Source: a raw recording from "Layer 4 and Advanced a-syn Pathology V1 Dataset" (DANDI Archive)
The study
Alpha-synuclein preformed fibrils, which seed Lewy-like aggregates, were injected into mouse primary visual cortex (V1), and neuronal calcium was imaged there in vivo: layer 4 at 3-6 months after injection, and Thy1-jRGECO1a mice at 11-13 months.

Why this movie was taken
One of many runs collected to follow V1 activity at an advanced stage. This is a spontaneous run (no stimulus listed) in live mouse 1229, 12 months after injection; the file does not say whether it received fibrils or was a control. Two-photon imaging of jRGECO1a, a red calcium indicator in excitatory neurons that brightens when they fire; it does not label aggregates. Left: fluorescence, fixed contrast, gamma 0.8. Right: same field, dF/F above each pixel's 30th percentile in this clip, 0% black to +36% white; decreases are not shown, fine speckle is noise and embossed edges are tissue motion. Excerpt of 600 of 3000 raw frames (10 per s), 4 averaged per frame: 150 frames, 0-59.6 s, about 0.4 s apart. Rigidly aligned (largest shift 4 px), smoothed in space and time; bleaching not corrected. Scale not recorded; view may be rotated or mirrored.

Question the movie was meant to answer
What spontaneous calcium activity, if any, occurs in this field, where and when, and how does it differ from noise or motion?

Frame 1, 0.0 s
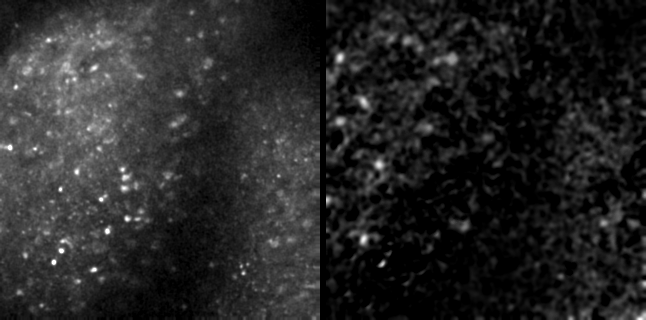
The field is a patch of V1 in a live mouse, where excitatory neurons carrying jRGECO1a sit in a felt of dendrites and axons, the neuropil. When such a neuron fires, voltage-gated channels admit calcium, the indicator brightens within tens of milliseconds, and the signal fades over a few hundred milliseconds or longer as calcium is pumped out. With no stimulus listed, any firing here would reflect ongoing cortical activity and behavioural state. Seeded alpha-synuclein could alter that activity, but this animal's treatment is unknown and aggregates are unlabelled.

The neuropil glows diffusely on both sides of a dark band, probably the shadow of an overlying blood vessel, where activity would be hard to detect. Many compact, very bright spots show little or no dF/F; they are probably not firing cells but lipofuscin or indicator held in lysosomes, both known in older or jRGECO1a-expressing neurons.

At this moment, several compact foci in the left-hand tissue stand above their own baselines, scattered rather than joined in one population event. Their size and smooth shape suggest a few active somata or processes, unlike the surrounding speckle. One frame cannot establish transients, and unbleached signal could raise early values, so their decay will be the test.

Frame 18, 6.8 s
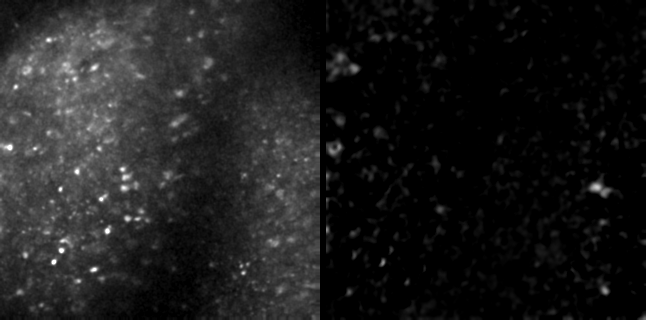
Individual neurons are firing at different times, with no sign of a field-wide burst. Next to a focus already raised at the start, a second compact one brightens strongly by 1.2 s, dims by 3.2 s, is bright again at 5.6 s and weak at 6.8 s, probably reflecting repeated bursts in one cell. Below them, a cell near the left margin saturates the display at 0.8-1.2 s and partly recovers near 2.8 s before fading. Other foci in the same tissue rise around 2.4 s and 4.4 s and are gone about a second later. Beyond the dark band, one cell flares near 3.2 s and a different pair brightens by 6.8 s, where a soma-like body also stands out more clearly in the fluorescence. These brief, asynchronous rises look like calcium transients and are too local and reversible for bleaching.

The neuropil's diffuse signal falls, partly returns at 4.4 s beyond the band, then falls again. That could be shared synaptic input, but a small focus shift is equally possible. The slivers and ring hugging stable bright spots are probably motion, including one lower-left sliver present at the start.

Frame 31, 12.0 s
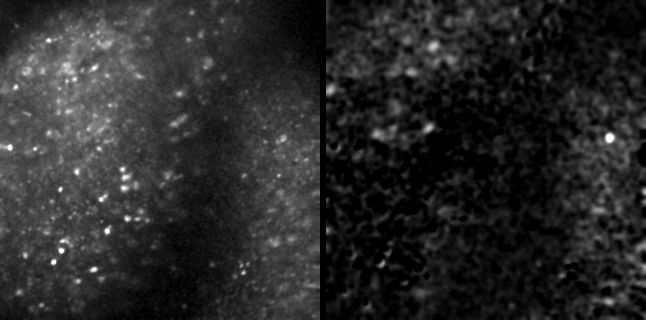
Neurons on both sides of the dark band keep firing at their own times. The upper-left cell that appeared to burst repeatedly stays active: its signal strengthens by 8.4 s, sags at 9.2-9.6 s, saturates the display at 10.0-11.2 s, when its body also stands out in the fluorescence, and is no longer distinct by 12.0 s. That long, strong rise probably reflects a train of spikes, with calcium summing faster than it is cleared. A separate cell in the same tissue appears by 8.4 s, is strongest at 8.8-9.6 s and is lost by 10.4 s. Beyond the band, the weaker cell of the pair lit at 6.8 s fires at 10.0-10.8 s while its brighter partner stays quiet, so the two are independently active neurons. A different cell lights up there at 12.0 s.

Neuropil brightens over the left tissue at 7.6-8.4 s, and beyond the band at 10.4 and again at 12.0 s. Shared synaptic input could do this, but embossed edges at 11.2-12.0 s and the straight lower border of the upper-left glow at 12.0 s favour some tissue motion.

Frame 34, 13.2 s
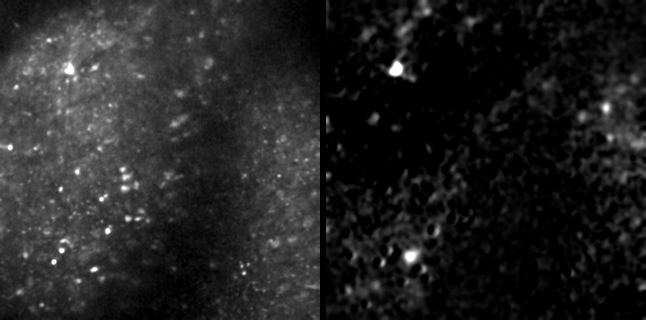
A neuron in the upper-left tissue fires hard, giving the clearest calcium event so far. Its body is absent from the dF/F at 12.0 s, bright by 12.4 s and saturating the display at 12.8-13.2 s, and it now stands out in the fluorescence too. Short processes extend from the soma, one upward and one obliquely down, as expected if back-propagating spikes also load the proximal dendrites. The fast rise and sustained plateau probably reflect a spike burst, with calcium entering faster than it is cleared.

Beyond the dark band, the cell lit at 12.0 s fades by 13.2 s while a neighbour peaks around 12.8 s. A lower-left focus builds from 12.8 to 13.2 s; its smooth, filled shape favours a transient despite motion edges nearby.

The neuropil around the upper-left neuron drops below baseline, mostly after that cell's onset. Reduced shared input or a focus shift could explain this, but general brightening cannot explain the somatic signal.

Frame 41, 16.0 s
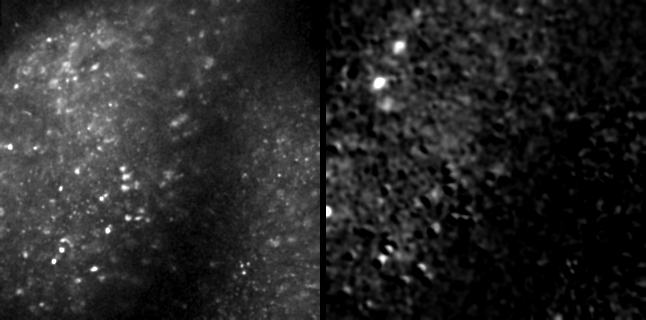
Activity passes from one neuron to others while the earlier bursts end. The strongly firing upper-left cell loses its signal over about a second, with only a remnant at 14.0 s and none by 14.4 s, as expected when spiking stops and calcium is cleared. Just above it, a focus emerges at 14.0 s and persists through 16.0 s. It outlasts that soma, so it is probably a neighbouring cell rather than its dendrite, which makes my earlier assignment of the upward process less certain. A third cell nearby is weak until 15.2 s, then saturates the display by 15.6-16.0 s. The lower-left focus stays bright to about 15.2 s and is mostly gone by 16.0 s, confirming a transient of some two seconds.

Beyond the dark band, neuropil and an elongated, possibly dendritic structure peak around 14.0 s and fade by 15.2 s, suggesting local input and firing. The later diffuse rise in the left tissue comes with embossed edges, so the tissue moves slightly. The stable bright spots change by only about 2%, however, on either side, so rising local input explains the glow better than tilt or refocusing.

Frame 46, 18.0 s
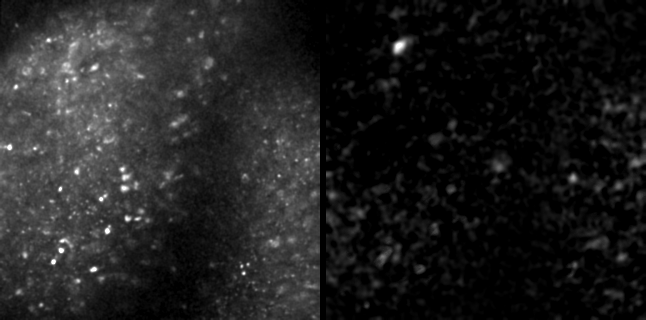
One upper-left neuron keeps firing while the activity around it dies away. Its signal, present since 14.0 s, persists throughout, strengthens around 17.2-17.6 s with a short oblique extension, perhaps a proximal dendrite, and remains strong at 18.0 s. Because it outlasts the loss of tissue-wide glow, it probably reflects repeated spiking that keeps calcium entry ahead of clearance.

The cell below it saturates the display until 16.4 s, falls from 16.8 s and is nearly gone by 17.6 s, a time course expected of calcium clearance after a burst. A focus at the left margin fades alongside it. Smaller foci between these cells and lower in the tissue flare around 16.8-17.6 s and fade, probably brief firing.

The left neuropil falls below baseline by 18.0 s as weak signal returns beyond the dark band. Stable bright spots in the left tissue keep their brightness while the neuropil around them dims. A focus change or tilt should alter those spots too, so the fall more likely reflects less activity in local axons and dendrites, although the subsiding motion edges show that the tissue also shifted a little.

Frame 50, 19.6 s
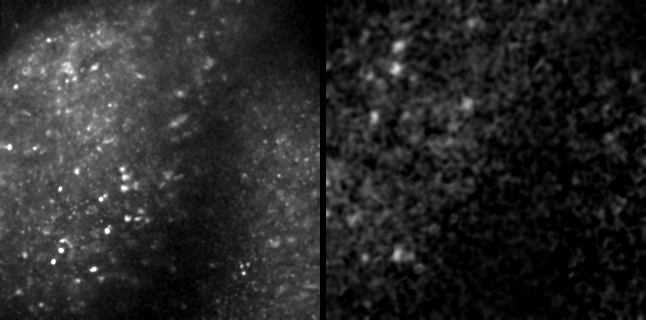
Neurons in the left tissue begin a new, loosely clustered round of firing. The long-active upper-left cell dims by 18.4 s but never returns to baseline and recovers partly by 19.2 s, probably because renewed spiking is topping up its calcium. Just below it, a second cell is absent at 19.2 s and bright at 19.6 s. Another soma-sized focus lower in the tissue builds from 19.2 s, and one nearer the dark band joins at 19.6 s. A separate lower-left cell rises by 18.8 s, peaks near 19.2 s and is still raised. Beyond the band, a compact focus peaks at 18.4 s and fades by about 19.2 s.

Neuropil signal shifts the same way: strongest beyond the band at 18.4 s, across the field at 19.2 s, then on the left at 19.6 s. Embossed edges are now slight, so shared synaptic input recruiting these cells, even a travelling wave, is again plausible. Slow tissue tilt remains possible, particularly as the dark left region at 18.4 s has a straight lower border.

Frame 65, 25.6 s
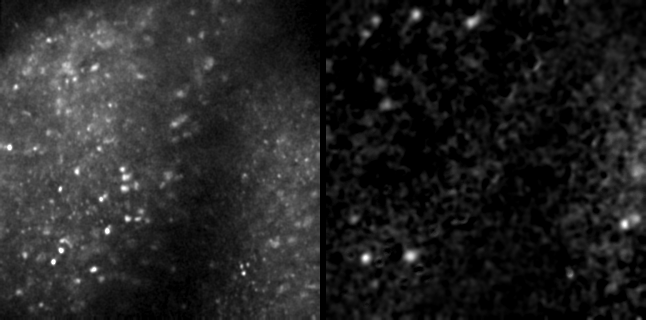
The neurons lit at 19.6 s burst strongly, hand over to others, and by 25.6 s scattered cells fire together. The upper-left cell that burst at 12.4 s saturates the display again at 20.0-20.4 s, and two cells along the upper edge fire with it around 20.4 s, while the long-active cell beside it is lost, probably because its spiking has stopped. Just below, another cell fires strongly from 21.2 to 22.0 s, with smaller foci beside and below joining by 22.4 s; most are gone by 23.6 s. One small focus in this cluster stays up from 19.6 to 23.6 s, suggesting sustained low-rate firing.

A lower-left cell saturates at 20.4-21.6 s, dims from 22.4 s, is silent at 24.4 s and fires again at 25.6 s, just after a cell to its left. Beyond the dark band, a focus active at 20.8-21.6 s also returns with a neighbour. The same two upper-edge cells fire again at 24.8-25.6 s, now with a third.

At 20.4 s and again at 25.6 s these cells rise against dark left neuropil, so general brightening cannot explain them, and their firing need not follow the diffuse input around them. The scattered order also weakens my travelling-wave idea.

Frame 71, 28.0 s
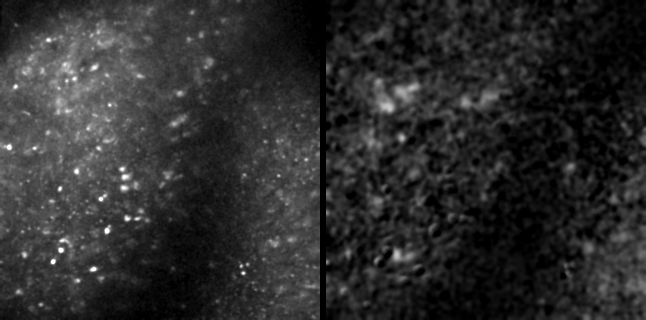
A large territory of the left tissue falls silent for about a second. From 26.0 to 27.2 s its diffuse neuropil signal drops, by about 11% at 26.8 s, behind one oblique border along the near flank of the dark band, while the tissue beyond loses little. The stable bright spots inside the dark territory do not dim; they are slightly brighter than usual. Tilt, focus loss or blood absorbing the light should have dimmed or altered them too, so the likelier reading is a real fall in calcium in local axons and dendrites. The upper-edge cells lose their contrast with their surroundings by 26.4 s, so their firing ends within this pause. It resembles a cortical down state, but with no electrical recording that is only a guess. Motion edges strengthen by 27.2 s, so the mouse may also stir.

The brighter lower-left cell outlasts its neighbour and fades to 26.8 s.

Neuropil rebounds above baseline by 28.0 s. Two irregular patches in the upper-left tissue, another pair nearer the band and a small focus below emerge at 27.6 s and mostly strengthen by 28.0 s. They exceed the surrounding glow, so cells and dendrites are probably firing together as input returns.

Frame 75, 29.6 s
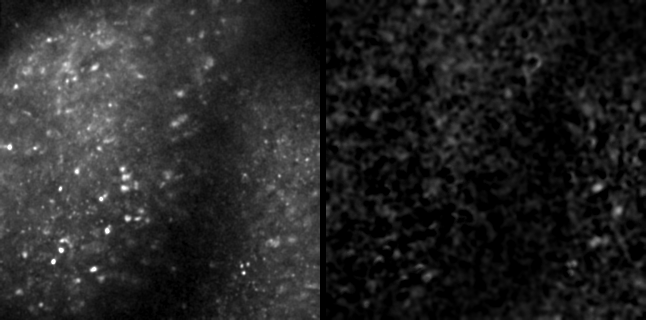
Activity shifts from the left tissue to neurons beyond the dark band, then quietens. The patches that appeared in the upper-left tissue at 27.6 s, and the pair nearer the band, dim by 28.4 s and are gone by 28.8 s. That is fast, but compatible with calcium clearance after a brief burst. Because they rose and fell together with the surrounding neuropil, they probably belonged to one short episode of local input.

Beyond the band, neuropil brightens toward the lower edge at 28.4-28.8 s, with a focus in the far corner that is lost by 29.2 s. Two neighbouring cells higher up peak near 28.8-29.6 s and remain raised at 29.6 s, after the surrounding glow has faded. That persistence favours real firing, probably continued spiking, over a general brightness change. The left neuropil has by then only returned to its usual level, and the stable bright spots on both sides hold steady, so the far-side glow fits local input better than tilt.

The thin ring around a stable body near the upper edge at 29.2-29.6 s is probably residual motion, though weak somatic calcium around a dim nucleus is possible.

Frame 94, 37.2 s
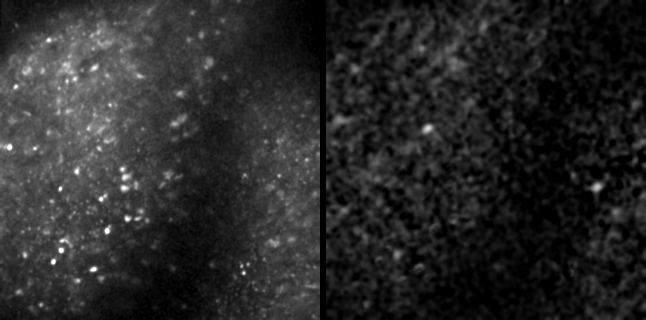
Individual V1 neurons keep firing sparsely, and some fire again after a pause. Beyond the dark band, a cell saturates the display at about 30.4 s, rising within a second, and is gone by 31.2 s; the same cell fires again near 34.0 s, so it is bursting repeatedly. Higher on that side, the upper of the two cells raised at 29.6 s fades by 32 s, is not distinct at 33.6-36.0 s, then is bright again at 37.2 s, a probable second burst; the lower is lost by 30.4 s. A cell at the upper edge of the left tissue is strong at 32.0 s, weak at 33.6 s, strong at 34.8-35.2 s and lost by 36.0 s. Its peaks come once against dark local neuropil and once in a quiet field, so general brightening cannot explain them.

Several left-hand foci appear together by 36.0 s as embossed edges return, so some may be motion. One compact focus, up since 35.2 s, remains bright at 37.2 s after its companions fade, making it probably a firing soma.

Neuropil favours the left at 30.8 s and the far side at 32.0 s, while the stable bright spots barely change, so separate local inputs are likelier than tilt. Near-quiet at 34.8 s shows no sustained population burst.

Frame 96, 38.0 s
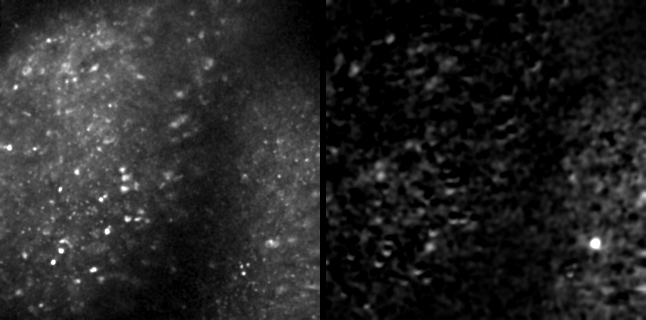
A neuron beyond the dark band fires strongly, at the same place as the bursts near 30.4 and 34.0 s, so this is probably a third burst of one repeatedly active cell. Its soma is at most faint in the dF/F at 37.2 s, saturates the display by 37.6 s and is larger and still saturated at 38.0 s, when the same body also stands out more in the fluorescence. A rise within one 0.4 s step that then holds probably reflects a train of spikes, with calcium entering faster than it is cleared. The faint glow around it at 37.6 s could be calcium in proximal dendrites or out-of-focus light.

The higher cell on that side, bright at 37.2 s, is weak by 37.6-38.0 s, so its second burst was brief. The compact left-hand focus fades over the same time, as expected of a short transient.

Neuropil falls on the left and rises on the far side as embossed edges strengthen. The stable bright spots on the left do not dim with it, so falling local input is likelier there than tilt. The modest far-side rise cannot account for the far brighter, filled soma, but makes the right-margin focus less certain.

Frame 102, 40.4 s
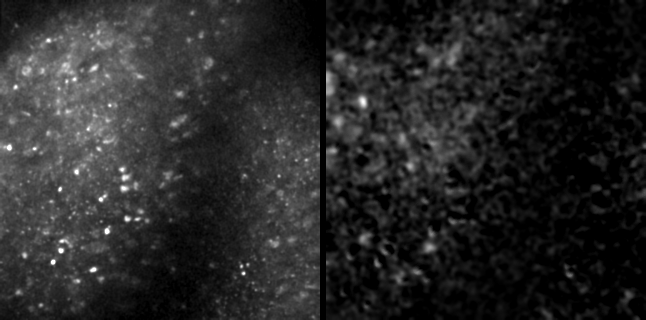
Beyond the dark band, firing passes between neurons and then stops. The strongly firing cell is smaller but still bright at 38.4 s and nearly lost by 38.8 s, as expected when a burst ends and calcium is cleared. A second cell nearer the lower edge is bright by 38.4 s, peaks by 38.8 s and fades from 39.2 s. Neuropil above them brightens to 38.8-39.2 s, breaks into small patches at 39.6 s and is nearly gone by 40.4 s. This local, patchy glow could be dendrites and axons driven by shared input.

In the upper-left tissue, a soma with a dim centre, probably its nucleus, peaks at 38.8-39.2 s against dark neuropil, then fades. It lies where a cell burst repeatedly in the first 11 s, so the same neuron is probably active again. Lower down, a focus persists throughout, strongest near 38.4 s, so sustained firing is likely, despite motion slivers nearby.

By 40.4 s the left neuropil brightens and a different compact cell stands out above it. A slight focus change could explain part of the neuropil's rise, but not so easily the cell's stronger local rise.

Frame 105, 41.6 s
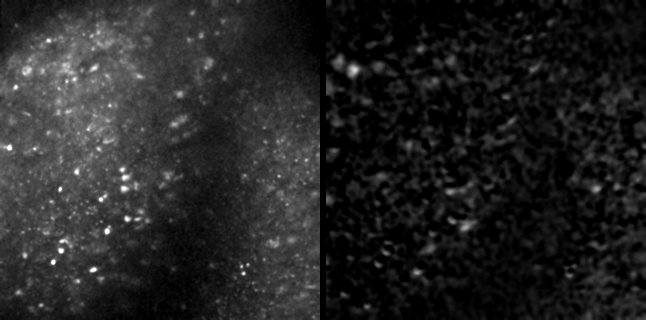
Firing passes among neighbouring upper-left neurons as the surrounding neuropil quietens. The compact cell bright at 40.4 s holds to 40.8 s, drops by 41.2 s and is nearly gone by 41.6 s, a short transient. Above it, a cell only faint at 40.8 s builds through 41.2 s and is the brightest by 41.6 s; it matches the soma with a dim centre that fired near 38.8 s, the dim centre probably being a nucleus that excludes indicator. A flanking cell stays moderately raised, while another peaks at 40.8-41.2 s and dims. This stepwise rise, against falling neuropil, favours spiking over general brightening.

Beyond the dark band, a focus absent at 40.4 s appears at 40.8 s, is strongest near 41.2 s and weakens by 41.6 s. It begins while local neuropil is still dark, so it is probably a brief burst, and it lies where a cell fired at 28.8 and 37.2 s.

Neuropil dims on the left and faintly returns on the far side. These changes are small enough that either local input or a slight focus change could cause them. The brightening beside stable spots next to the band is probably motion.

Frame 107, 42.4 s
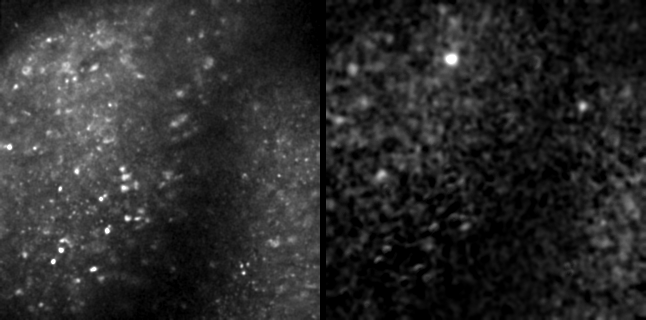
Firing moves to another upper-left neuron as the previously brightest cell falls silent. The new cell, nearer the dark band, shows at most a faint signal at 41.6 s, is bright by 42.0 s and saturates the display at 42.4 s. This continued climb probably reflects a spike burst whose calcium entry outpaces clearance. The earlier cell holds to 42.0 s, then drops while local neuropil is rising, so its fade is probably calcium clearance after spiking stops rather than a loss of general brightness.

Lower in the left tissue, a focus emerges at 42.0 s and persists, and another at the far edge of the dark band strengthens from faint to distinct by 42.4 s. Both are probably cells beginning to fire, while the far-side focus seen at 41.2 s is lost.

Neuropil brightens modestly on both sides together, which simple tilt explains less well than the earlier alternation. Shared synaptic input is plausible, but edges persisting in the lower-left tissue leave a focus shift possible.

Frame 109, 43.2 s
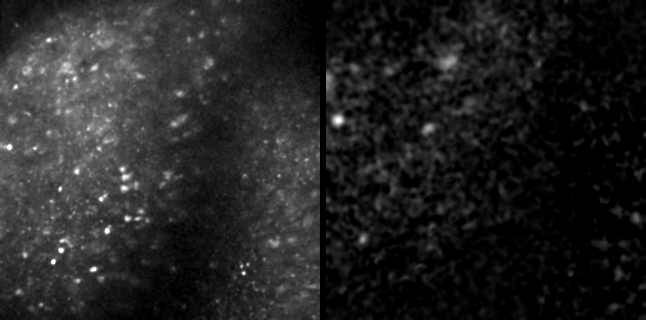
Firing moves from the strongly active upper-left neuron to other cells in the left tissue. That neuron is still bright at 42.8 s but only a weak, diffuse patch remains by 43.2 s, as expected when its burst ends and calcium is cleared; the local neuropil changes much less. The focus lower in the left tissue fades by 42.8 s, so it was briefer than I suggested.

Near the left margin, a compact cell climbs from weak at 42.4 s to very bright by 43.2 s, probably a growing spike train. A second focus nearer the dark band and a weaker lower-left one also emerge, as embossed edges subside, which favours firing over motion.

Beyond the band, neuropil collapses to near or below baseline, falling about 8% in under a second. A few compact foci stand out at 42.8 s and weaken by 43.2 s, perhaps brief somatic firing, and the cell at the band's far edge disappears during the same drop. The stable bright spots on that side do not dim and the left neuropil falls much less, so waning input to the far territory, quieting its cells too, explains this better than tilt or focus loss.

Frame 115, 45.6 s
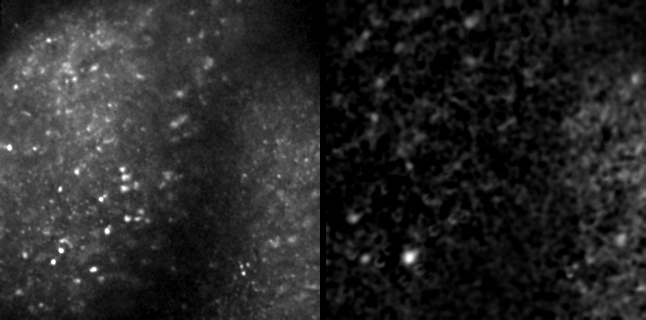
Neurons on opposite sides of the dark band burst almost together, then another cell lower in the left tissue fires for longer. The upper-left cell that burst at 12.4 and 20.0 s appears again at 43.6 s, saturates the display at 44.0-44.4 s, when it also stands out in the fluorescence, and is weak by 44.8 s. A far-side cell follows nearly the same course and is lost by 45.2 s. It rises while the local neuropil is dark and fades as that neuropil brightens, so spiking and calcium clearance explain it better than general brightness. These same two cells also overlapped at 12.4-12.8 s, which makes common input more plausible, though two coincidences could still be chance.

The left-margin cell is silent by 44.0 s, so its spike train was short. A cell at the upper edge fires at 44.4-44.8 s, and smaller foci below the upper-left cell flare and fade around the same time.

The lower-left cell builds from 44.0 s and remains saturated at 45.6 s, probably through continued spiking. Its filled shape, apart from the stable spots, argues against a motion edge. Neuropil rises about 8% beyond the band while the left changes by about 1%, unlike the mirrored swing expected of tilt.

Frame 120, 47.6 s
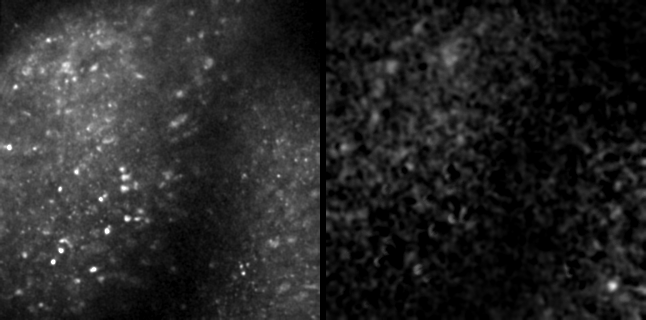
Two neighbouring upper-left neurons burst together but recover separately. The lower one, which also fired near 16 and 22 s, is already faint at 45.6 s, brightens by 46.4 s, saturates the display at 46.8 s and drops by 47.2 s. The upper one appears by 46.4 s and stays saturated through 47.2 s, also standing out in the fluorescence, then falls to a weak patch by 47.6 s. It lies just beside the cell that burst at 44.0 s but is a separate body. Their rise against dark neuropil and staggered decay favour two cells with separate spike trains over a focus shift. Shared input could explain the overlap.

Across the dark band, two foci at the field's edge are strong at 46.4-47.2 s and lost or fading by 47.6 s, probably also firing, though the edge makes them less certain. A compact cell near the lower far corner then appears at 47.6 s, while the lower-left cell fades from 46.0 s, ending its longer train.

Embossed edges peak near 46.4 s, so the tissue moves, but as neuropil fades on the far side and rises on the left by 47.6 s the stable bright spots do not follow it. Separate changes in local input are therefore likelier than tilt. The broad upper-left patch emerging then may be part of that rise.

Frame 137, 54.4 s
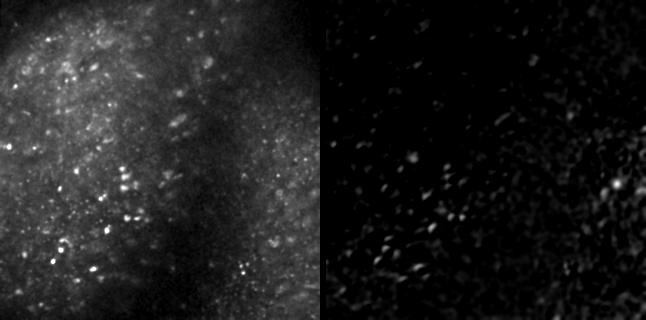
Neurons on both sides of the dark band keep firing separately, although the tissue sits slightly displaced for much of the time. Beyond the band, the corner cell is gone by 48.8 s, when two other foci are up; both are lost by 50.0 s.

A lower-left cell gives the clearest event. It is weak at 50.0 s, saturates the display at 51.2-52.0 s and is gone by 53.2 s. It lies against a stable bright spot, but its filled signal vanishes while the slivers beside similar spots persist, so a spike burst and calcium clearance explain it better than motion. A focus in the upper-left tissue raised at about 51.6-52.4 s is probably a weaker burst. Another, rounder focus fires at 53.6-54.0 s and is already fading at 54.4 s.

By 54.4 s a far-side cell, not distinct at 53.2 s, fires strongly, well above its raised neuropil. The left neuropil has fallen below baseline, leaving mainly slivers. Those slivers have persisted since 50.0 s, showing a shift that holds. But the neuropil was bright at 51.2 s in that same displaced position, and the stable spots have not dimmed since, so its later fall probably reflects waning local input rather than the displacement.

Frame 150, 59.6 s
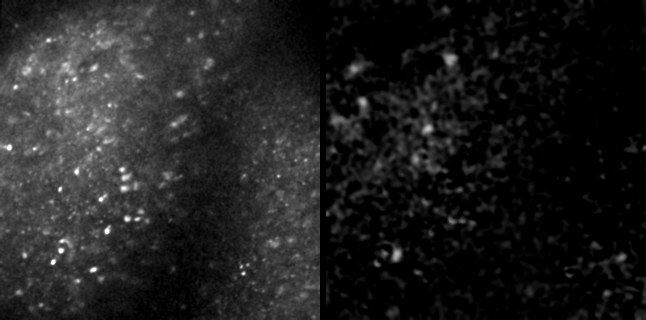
Neurons on both sides of the dark band keep bursting briefly in turn, and the clip ends with no field-wide burst. The far-side cell is lost by 55.2 s, when a cell low in the left tissue lights up; it peaks near 55.6 s and has largely faded by 56.8 s. The lower-left cell active at 51.2 s saturates the display again at 58.0-58.8 s and is fading at 59.6 s. Beyond the band two cells fire together: one bursts at 58.0-58.8 s where earlier bursts occurred at 30.4, 34.0 and 37.6 s, and its neighbour, weaker at 58.0 s, saturates by 58.4 s and stays saturated at 58.8 s as the neuropil around it goes dark, strong evidence for spiking.

The rounder focus of 54.4 s returns at 58.8 s beside another, supporting a soma that fires again. By 59.6 s several upper-left cells are active together within brightened neuropil, after a quiet spell in that tissue, perhaps through shared input.

Motion slivers nearly vanish at 56.0 and 59.6 s, so the displacement comes and goes. Neuropil beyond the band falls about 10% from 58.4 to 59.2 s while the stable bright spots change little, again favouring a loss of local input over tilt.

